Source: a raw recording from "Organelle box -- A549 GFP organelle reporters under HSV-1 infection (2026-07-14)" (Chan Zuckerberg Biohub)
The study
Live A549 human lung adenocarcinoma cells, each well carrying one GFP-tagged organelle marker, are left uninfected or given mCherry-tagged herpes simplex virus 1 (HSV-1) at MOI 3 and imaged every 3 hours on a spinning-disk confocal.

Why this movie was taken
It is one field of many in a systematic collection, not chosen for what it shows. This well (C1) received virus; other movies with this marker show infected wells C1 and D1 and uninfected wells A1 and B1. Four panels show the same field: top left, GFP-tagged NCLN, an endoplasmic reticulum marker (maximum projection, which may not span the cells' whole depth); top right, label-free phase, one plane; bottom left, the virus's mCherry, which fills infected cells, one plane; bottom right, Hoechst (DNA), one plane. There are only 7 frames, at 0, 3, 6, 9, 12, 15 and 18 h after virus was added, so cells can move, divide or detach unseen between frames. Scale 0.351 µm per pixel. Fluorescence is shown with fixed contrast and gamma 0.7; the brightest parts can saturate. Bleaching, drift and focus are not corrected.

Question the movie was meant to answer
Do the endoplasmic reticulum marker, cell shape, nuclei and viral mCherry signal change over 18 h after virus is added, and if so when and in which cells?

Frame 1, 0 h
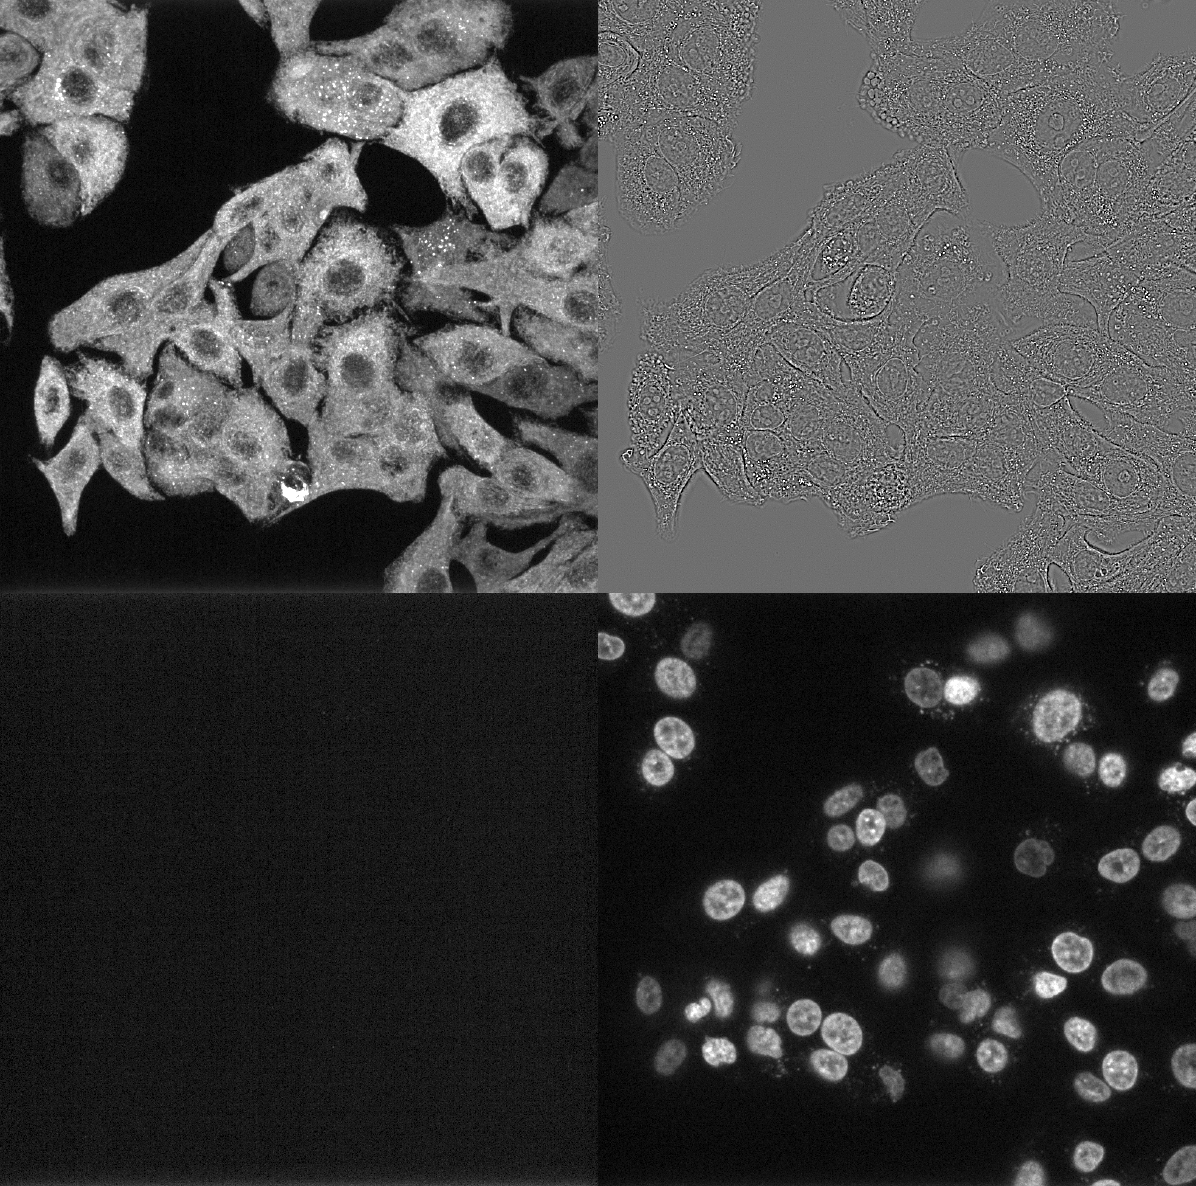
These A549 cells are lung epithelial tumour cells growing as a patchy, still-spreading sheet, and the experiment asks how HSV-1 will remodel them. NCLN (nicalin) sits in the ER membrane, where other work places it in a translocon complex that helps insert multipass membrane proteins. The ER is continuous with the outer nuclear envelope. From other work, HSV-1 capsids deliver their DNA through nuclear pores, the genome is transcribed and replicated in the nucleus, viral glycoproteins are made in the ER, and new capsids leave through the nuclear envelope. The virus therefore draws on both labelled compartments, while mCherry reports viral gene expression rather than entry.

At 0 h no cell shows mCherry above background, as expected before the reporter has had time to be made. NCLN fills the cytoplasm out to ragged, thinning margins and is dimmer over nuclei; its level varies between neighbours, and the small bright puncta in many cells are of unknown identity. Most cells are flat and attached, with oval nuclei whose Hoechst texture shows ordinary chromatin domains. A compact, intensely bright body at the lower edge of the main cluster is probably a dying cell or its remains, too early to blame on infection.

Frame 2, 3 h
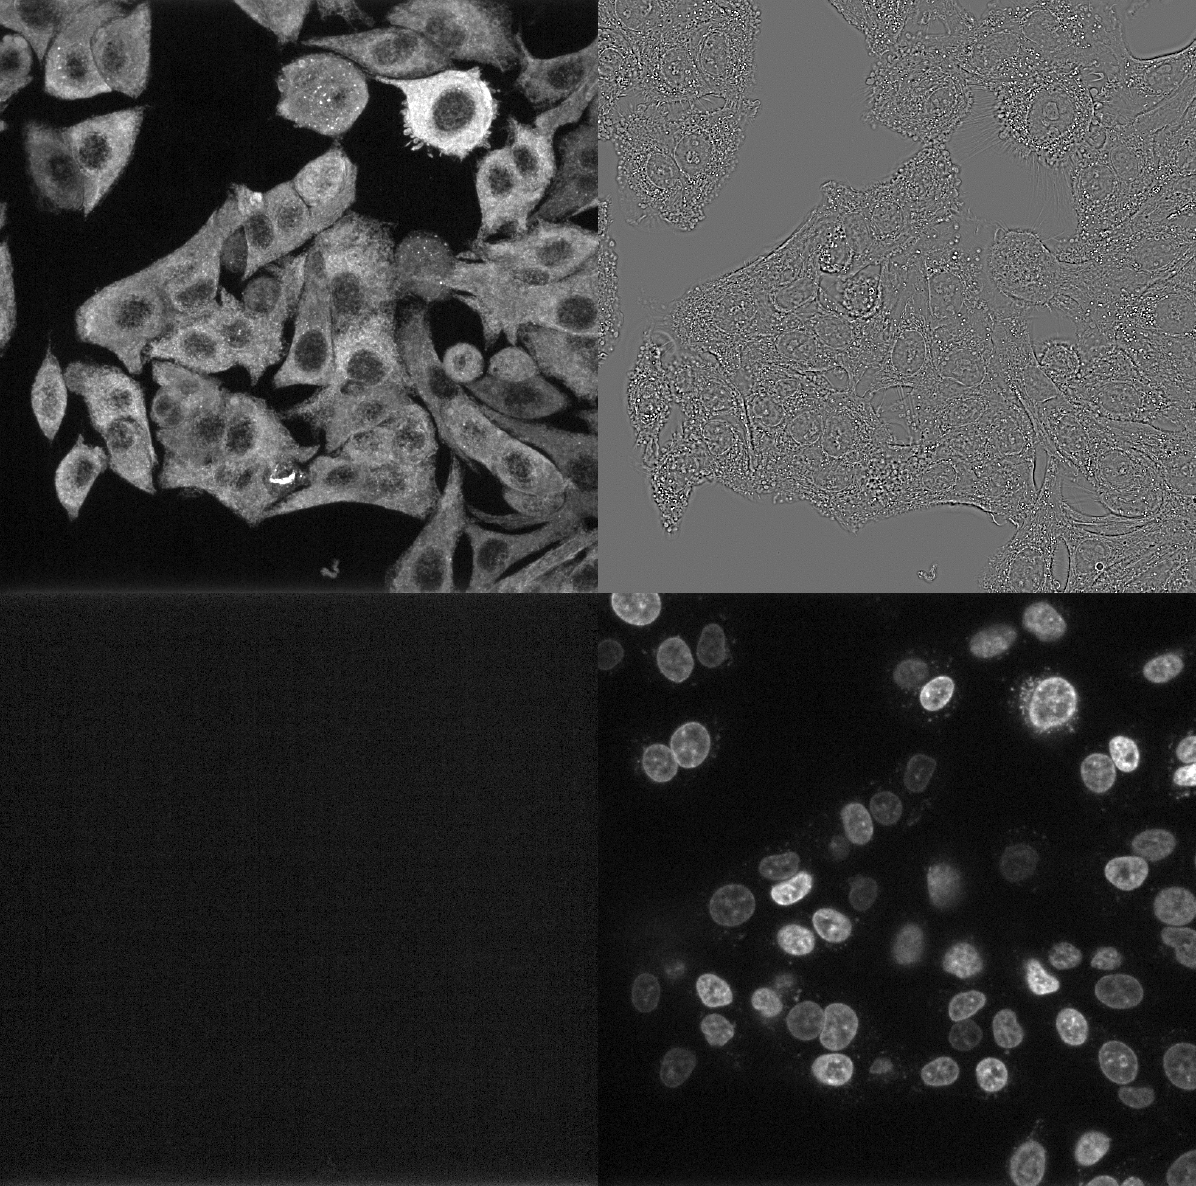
The cells are pulling in and rearranging before any of them makes detectable mCherry; the area they cover falls slightly, from about 68% to 63% of the field. A strongly NCLN-positive cell that was broadly spread near the top of the cluster has contracted into a compact, spiky-edged cell. Phase shows fine fibres radiating across the substrate it vacated, probably retraction fibres still anchored at old adhesions. Its brighter NCLN probably reflects the same ER packed into a smaller, thicker cell rather than new protein. Its punctate neighbour and a dim cell at the cluster's edge have also rounded up, and gaps have opened between other cells.

Early viral proteins could be loosening adhesion. Ordinary migration of single cells would look similar, but uninfected A1 fields spread slightly over the same 3 h, so stress shared by the whole plate is a weaker explanation. Two small round cells with small paired nuclei, where one larger nucleus lay before, are probably new daughters from an unseen division.

NCLN puncta look sparser in many cells, while the ER still fills the cytoplasm and nuclei keep their chromatin texture. The lack of mCherry does not rule out infection: genomes may have reached nuclei without enough reporter accumulating.

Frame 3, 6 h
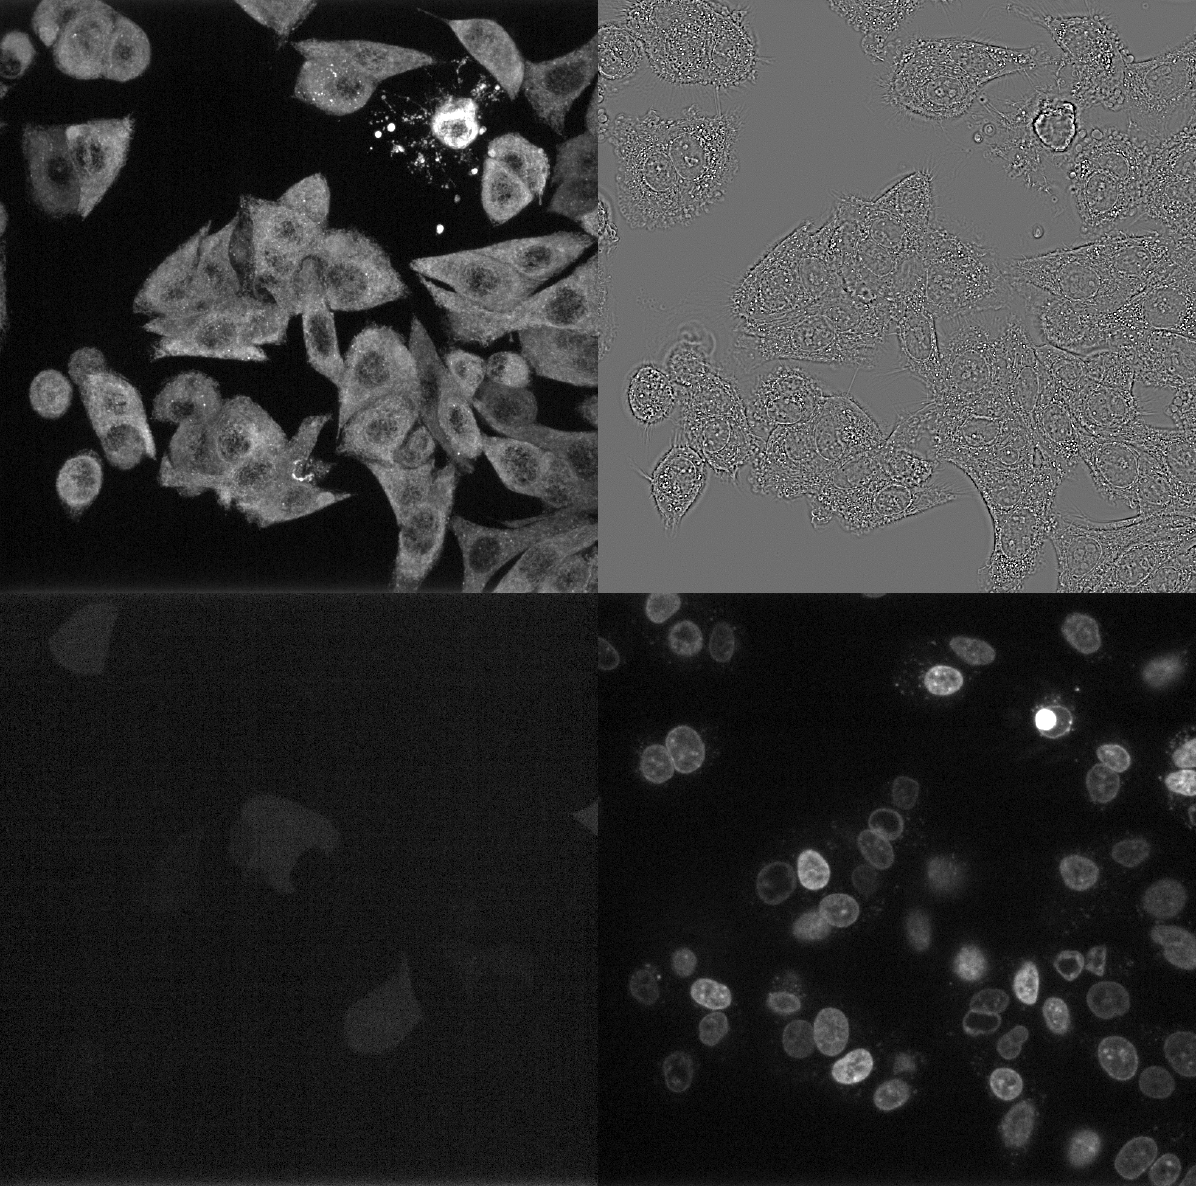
Infection has now become visible: a few cells make faint mCherry, so viral genomes are being expressed in them. The clearest are one in the upper-left group, one in the central cluster and one toward the lower right, with fainter signal in a few others. Several nuclei at these sites, including those of the two small probable daughters, have lost interior Hoechst texture and become rimmed. In other HSV-1 work, growing replication compartments push host chromatin against the envelope (PMC6832731), which probably explains this. Uneven mCherry suggests that cells differ in viral dose or timing.

The sheet has split into compact islands, its cover falling from about 63% to 49% of the field, and some edge cells have rounded, including mCherry-negative ones. Uninfected fields were spreading over this period, so the retraction is probably tied to infection, with the reporter lagging behind it in some cells. NCLN still fills the cytoplasm, without obvious ER collapse.

The strongly NCLN-positive cell has died, leaving a shrunken body, ER-marked fragments and an intensely condensed DNA mass. Its contraction at 3 h was therefore probably early dying; without mCherry, the virus's role is unclear.

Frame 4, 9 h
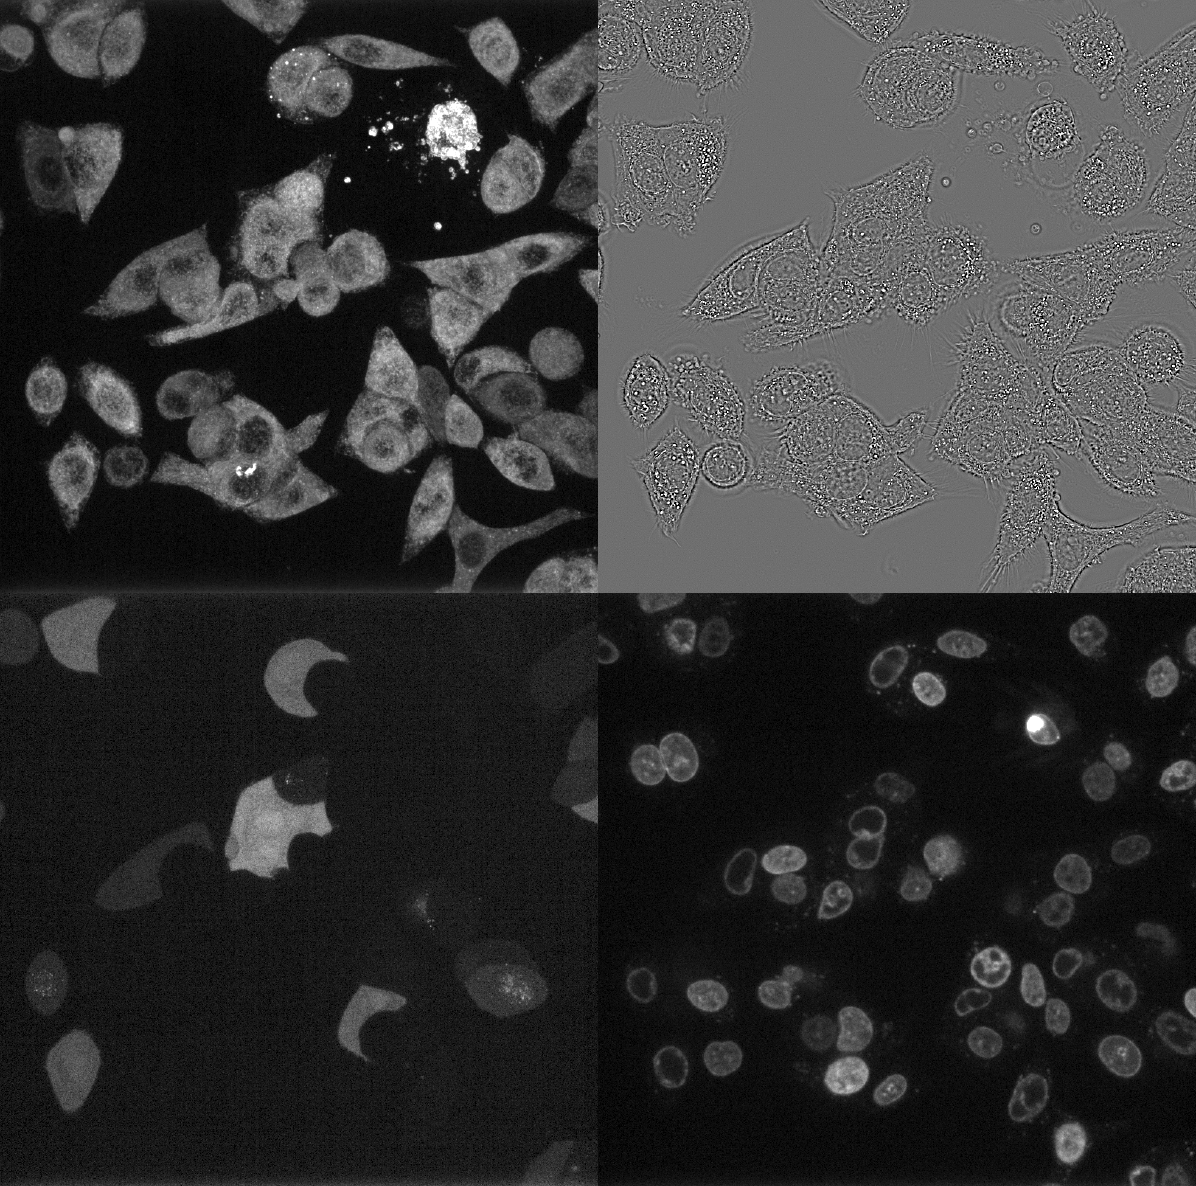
Viral gene expression is rising steeply and appearing in more cells. The three clearest mCherry-positive cells at 6 h are now much brighter, while others have just become detectable, consistent with staggered infection. Many positive cells have rimmed nuclei with emptied interiors, and mCherry-negative neighbours pressed against two of them keep textured chromatin. This strengthens the case that growing viral replication compartments are displacing host chromatin, although Hoechst does not show viral DNA directly.

Several cells have lost their broad margins and become spindle-shaped or round, probably through weakened adhesion and altered cytoskeleton. Rounded mCherry-negative cells still leave infection ahead of the reporter, or another stress, possible. Two positive cells form crescents around rounded, negative neighbours; the sharp mCherry boundaries argue against cytoplasmic fusion there, though not against overlap or one cell partly engulfing the other.

NCLN still fills most cells' cytoplasm, so the ER is being reshaped with the cells without general loss. Small mCherry puncta in a few cells are unidentified.

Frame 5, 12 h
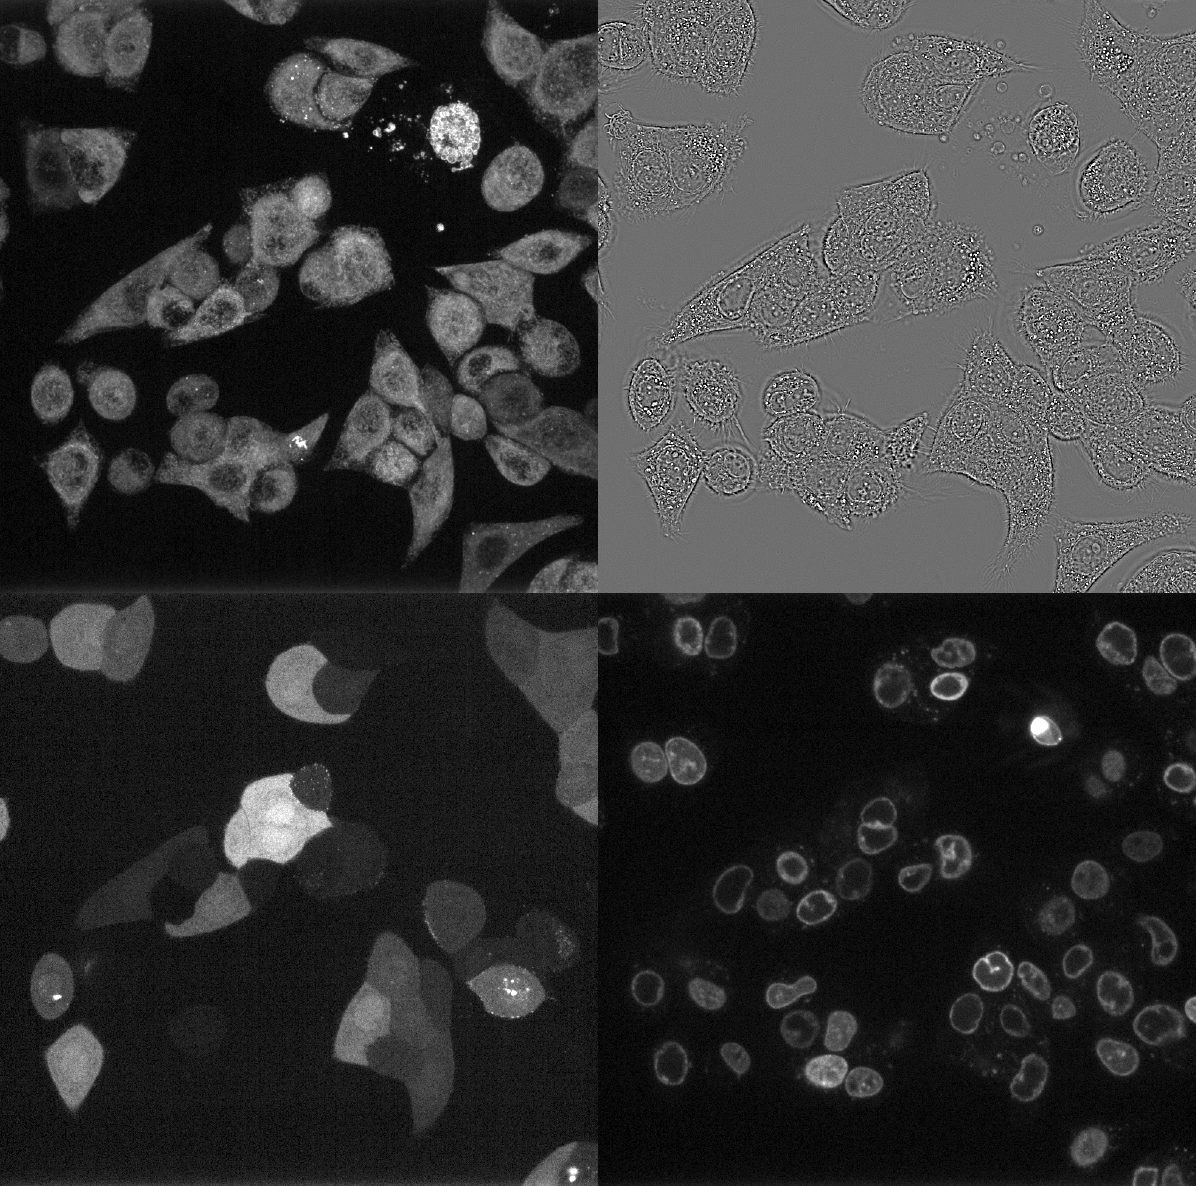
Viral gene expression has appeared in much of the culture, with mCherry now covering roughly two thirds of the cell area. In the lower-right island, neighbours around the earlier crescent cell now make mCherry at stepped levels, and the cell cupped by the upper crescent has turned faintly positive as its textured nucleus became rimmed. Sharp boundaries between them suggest separate infections rather than cytoplasmic sharing. A cell just below the brightest central producer, undetectable at 9 h, has already reached the range of the brighter island cells. One newly positive island cell already had marginated chromatin at 9 h, so nuclear remodelling can precede detectable reporter. Late primary infections probably explain many new positives, though spread from early producers is possible.

The left-hand pair remains mCherry-negative with largely textured nuclei, as do most cells of the lower cluster, so progress is still uneven.

Cells at the upper right that were barely above background at 9 h are now clearly positive yet broadly spread, so rounding is not a reliable marker of infection here. NCLN still fills the cytoplasm, without consistent ER collapse. mCherry puncta have brightened inside some cells and appeared along some margins; these could be endosomes, viral assemblies or attached material.

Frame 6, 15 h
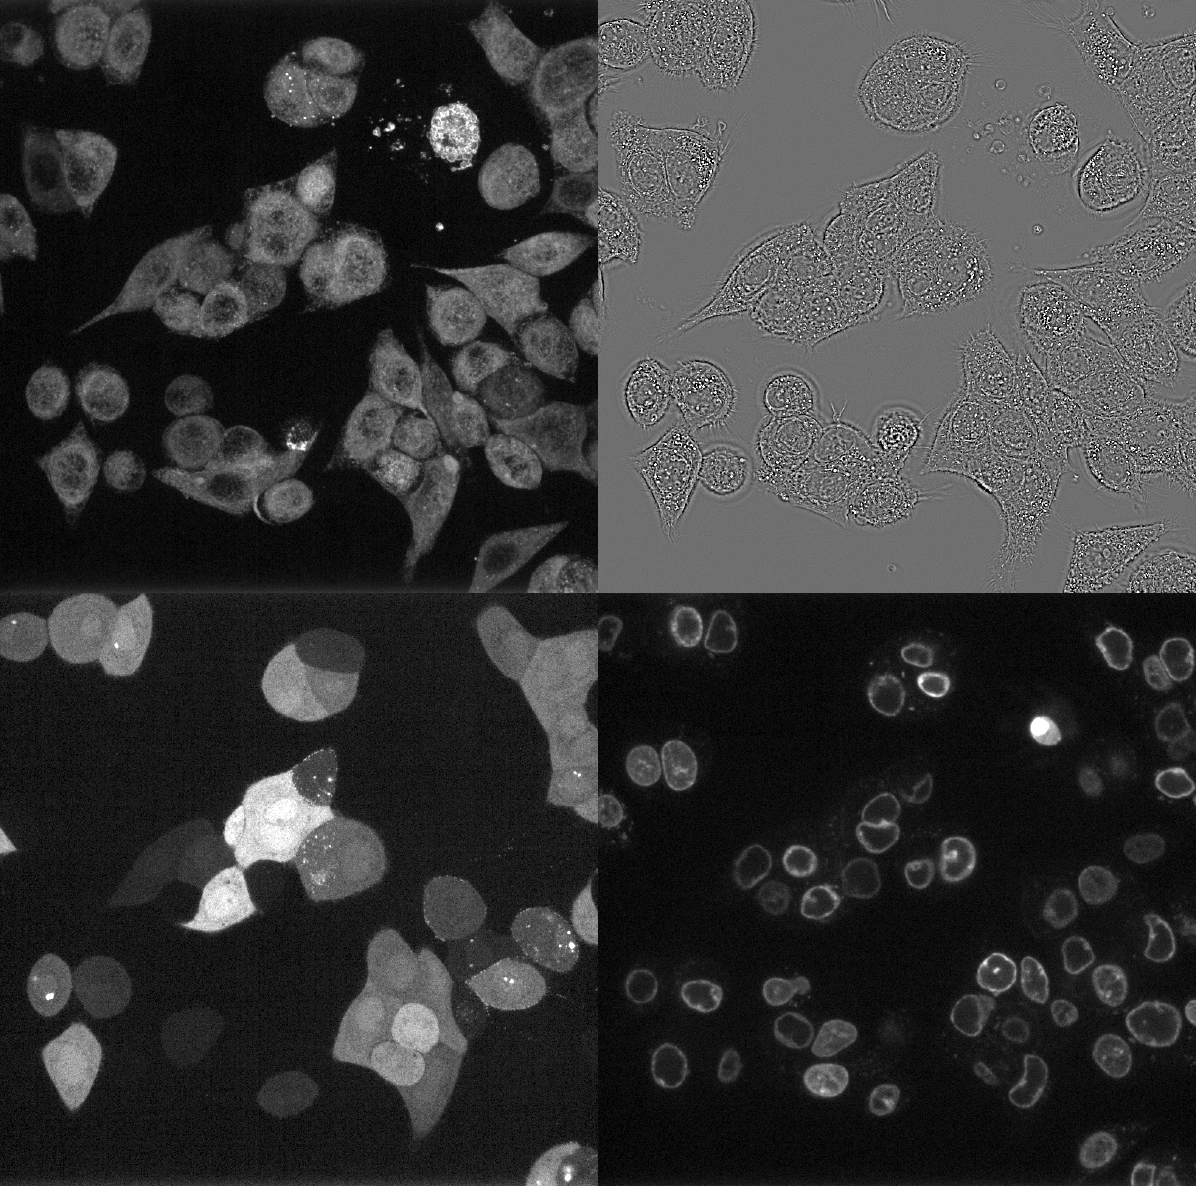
Viral expression is deepening in cells that were only faintly positive at 12 h, while new cells still join. The steepest rises are in late starters: the cell just below the central producer has nearly reached its level, and the two round cells in the lower-right island, dim at 12 h, are now its brightest. Beside the central producer, two adjoining cells have also brightened strongly. mCherry puncta are concentrated in the one that touches the producer, and the smaller neighbour above has larger internal puncta and a beaded contact edge. This favours local transfer or uptake of mCherry-containing material, although assemblies made within these cells remain possible.

The outer island cells have moved closer in mCherry, but each keeps its own level and border. The brightest of them did not lose signal as the others rose, so their expression is probably converging rather than being shared through fusion.

The upper crescent group has pulled into one compact mass, probably through weakened adhesion, and its former spindle cell, barely positive at 12 h, is brighter. The left-hand pair remains negative with textured nuclei, while NCLN still fills most cells. In the lower cluster, a round, vacuolated body with bright NCLN clumps now stands apart. It probably is the clumped dying cell or remnant present there since 0 h, rather than a newly dying cell.

